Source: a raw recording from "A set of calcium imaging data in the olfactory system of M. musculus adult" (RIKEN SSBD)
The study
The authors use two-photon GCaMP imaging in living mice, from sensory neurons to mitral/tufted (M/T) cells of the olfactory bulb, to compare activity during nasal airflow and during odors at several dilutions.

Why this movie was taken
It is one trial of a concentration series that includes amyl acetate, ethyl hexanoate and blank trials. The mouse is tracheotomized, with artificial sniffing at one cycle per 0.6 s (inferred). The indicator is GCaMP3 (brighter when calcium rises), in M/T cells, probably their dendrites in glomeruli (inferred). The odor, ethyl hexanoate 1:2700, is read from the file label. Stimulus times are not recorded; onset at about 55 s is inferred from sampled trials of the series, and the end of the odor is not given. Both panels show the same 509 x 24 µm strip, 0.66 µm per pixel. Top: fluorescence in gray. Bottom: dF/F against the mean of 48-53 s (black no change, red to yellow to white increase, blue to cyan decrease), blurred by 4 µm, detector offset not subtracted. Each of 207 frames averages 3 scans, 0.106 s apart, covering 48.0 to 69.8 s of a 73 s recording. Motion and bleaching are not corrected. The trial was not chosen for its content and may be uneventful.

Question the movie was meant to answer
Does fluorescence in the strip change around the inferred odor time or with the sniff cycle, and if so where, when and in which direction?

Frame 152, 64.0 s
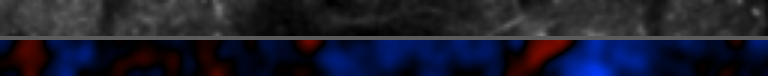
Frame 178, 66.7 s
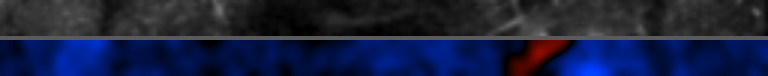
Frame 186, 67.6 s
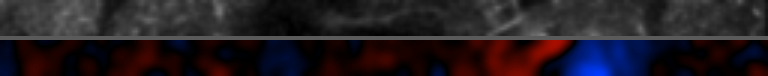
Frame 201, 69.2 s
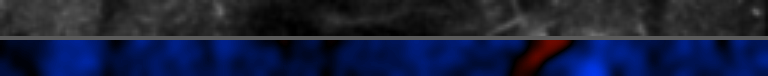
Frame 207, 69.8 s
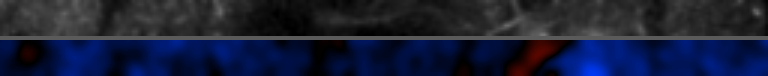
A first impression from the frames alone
After its odor response the glomerulus stays below its pre-odor level and nearly loses its airflow rhythm while other regions keep cycling. Frames: after the last burst near 61.7 s, calcium passes baseline by about 62.6 s and remains low from 63.0 s to the end. The per-sniff swing is only about a quarter to a third of its pre-odor size, and the border at the right-hand gap is sharp. The neuropil beyond the left gap cycles at nearly full strength at the same time. Companion trials reportedly show the same after-effect in another glomerulus after amyl acetate. Inference: strong drive may leave one glomerulus briefly unable to follow airflow, through lasting periglomerular or granule inhibition, presynaptic depression of sensory terminals, or receptor adaptation. A uniform drift would not remove the rhythm.

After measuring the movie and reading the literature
Some strongly excited glomeruli go quiet after odor
After a strong odor response, the most excited glomerulus in the strip drops below its starting brightness and nearly stops following the rhythmic airflow for at least 7 seconds, while nearby glomeruli that the odor had inhibited regain the rhythm; some other excited regions also keep it, so excitation alone is not enough.

What is missing comes first. No sensory axons were imaged, no synapse was blocked and the movie ends before recovery, so the cause is untested.

What is seen: before the odor, every glomerulus in this strip brightens and dims with each artificial sniff. Ethyl hexanoate strongly excites one of them (D) and inhibits B and E. After about 62.5 s D settles 23% below its pre-odor mean and its sniff rhythm is only 0.28-0.29 of its earlier size until the end. B, inhibited during the odor, is back to 0.94-0.99, so airflow still arrives.

The companion trials give a natural swap. Amyl acetate excites B and inhibits D. B then loses its rhythm in 3 of 3 trials (0.11-0.16 at first, 0.26-0.34 later) and ends below baseline, while D recovers in about 1-6 s and reaches up to 1.7-fold in one trial. In the blank neither loses its rhythm. That makes 4 of 4 odor trials, but two glomeruli in one mouse, with one ethyl hexanoate trial.

The rule has limits. In 32-px bins over all five movies, none of the 53 bins with mean response below +10% lost half its rhythm, but only 14 of 21 bins above +50% did. Two regions answered the 'blank' with peaks near +100% and kept cycling. Excitation therefore appears needed but not sufficient. E, inhibited, recovered slowly after the strongest amyl acetate trial (0.54 at 65 s, 0.91 at 69 s).

Could processing produce it? Averaging three scans and blurring act equally before and after. Color panel, gray panel, and each half of the strip give the same loss, though the size of the level drop depends on the offset. Only 24 µm of one plane is seen, and a local focus change near the crossing dendrites remains possible. Bleaching cannot turn 23% dimming into 72% rhythm loss. A sensor near its floor may contribute, but in one trial the rhythm is gone while B is still 35% above baseline.

I favour, at about 45%, adapted sensory neurons that no longer respond to plain airflow, in line with PMC4585128 and PMC8059884. Inhibition inside the glomerulus, presynaptic depression or intrinsic M/T adaptation are nearly as likely.

The general phenomenon is known: PMC13066794 reports suppression of excited and rebound of inhibited M/T glomeruli after odors in awake mice. What I did not find in print is the loss of airflow rhythm. The probable source paper could not be opened and may plot these traces.

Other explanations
1. Intraglomerular or granule-cell inhibition, presynaptic GABA-B/D2 depression, or M/T intrinsic adaptation (about 40% together). For: these also follow excitation. Against: 7 s is long for a spike afterhyperpolarization. Not separable with these data.
2. Sensor near its floor (about 7% as sole cause; may contribute). For: D's post-odor level matches its silenced level under amyl acetate (-16 to -24%), and level and rhythm ratio correlate across bins (Spearman 0.67). Against: in Aa 1:100 B's rhythm is 0.11 while its level is +35%, and C falls -23% in the main movie yet keeps 0.82.
3. Lingering odor that holds the glomerulus tonically active. Possible for the slow decay of B in Aa 1:100, but not for the levels below baseline in D and B (about 2%).
4. Bleaching or scale change (<2%): a 23% dimming would cut rhythm by about 23%, not 72%.
5. Motion or z-shift (about 3%): the effect swaps glomeruli with the odor, appears in both halves of the strip and is absent in the blank. A check is the evidence for a local contribution.
6. Airflow change at odor offset (<2%): A, B, C and E cycle at 0.80-1.00 at the same time.
7. Lateral inhibition (<5%): inhibited glomeruli recover, though not all at once. D needs about 1-6 s; E after Aa 1:100 is still 0.54 at 65 s and 0.91 at 69 s.

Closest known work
Nearest: PMC13066794 (opened): awake Thy1-GCaMP6f mice, M/T glomerular dendrites, 5 s odors. Glomeruli excited by an odor are suppressed afterwards and inhibited ones rebound; inverted OFF responses persist. Same: that pattern. Differs: awake natural breathing; the passages read do not measure the per-sniff airflow rhythm. What is left as new is only the loss of the airflow rhythm in the excited glomerulus, in a tracheotomized mouse with fixed artificial sniffs.
PMC4585128 (opened): after 30 s of odor, M/T glomerular responses fall to about 70% at 1 min; attributed to peripheral adaptation. Tests later odors, not plain airflow.
PMC8059884 (opened): suppressed M/T calcium with reduced glutamate, measured mostly during odor.
PMC7378796 (opened): sniff-locking of OSNs and M/T cells; no post-odor loss in the passages read.
PMC3578271 (opened): OFF and inhibited juxtaglomerular cells; inhibited ones often return rapidly to baseline.
PMC6397952 (opened): M/T cells coding concentration decrements; adaptation proposed.
PMC13116878 (opened): glomerulus-specific basal activity driven partly by airflow.
PMC5719977 and PMC11908152 (opened): no passage matched the words searched.

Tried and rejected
Uniform bleaching, detector offset, duplicate frames and in-plane motion were rejected. Gamma, color panel against gray panel, and top against bottom half make no difference to the rhythm loss. Sensor floor as sole cause was rejected. A post-odor dip alone does not remove rhythm: in the blank, A and C dip -9% and -14% yet keep 0.91 and 0.88. The 'blank' is not inert: A and C answer at about 55 s. My own rule that any strongly excited region loses the rhythm was rejected. Not testable: a dose relation (one Ehx trial; B already lost at all three Aa dilutions), recovery time (movie ends), presynaptic origin.

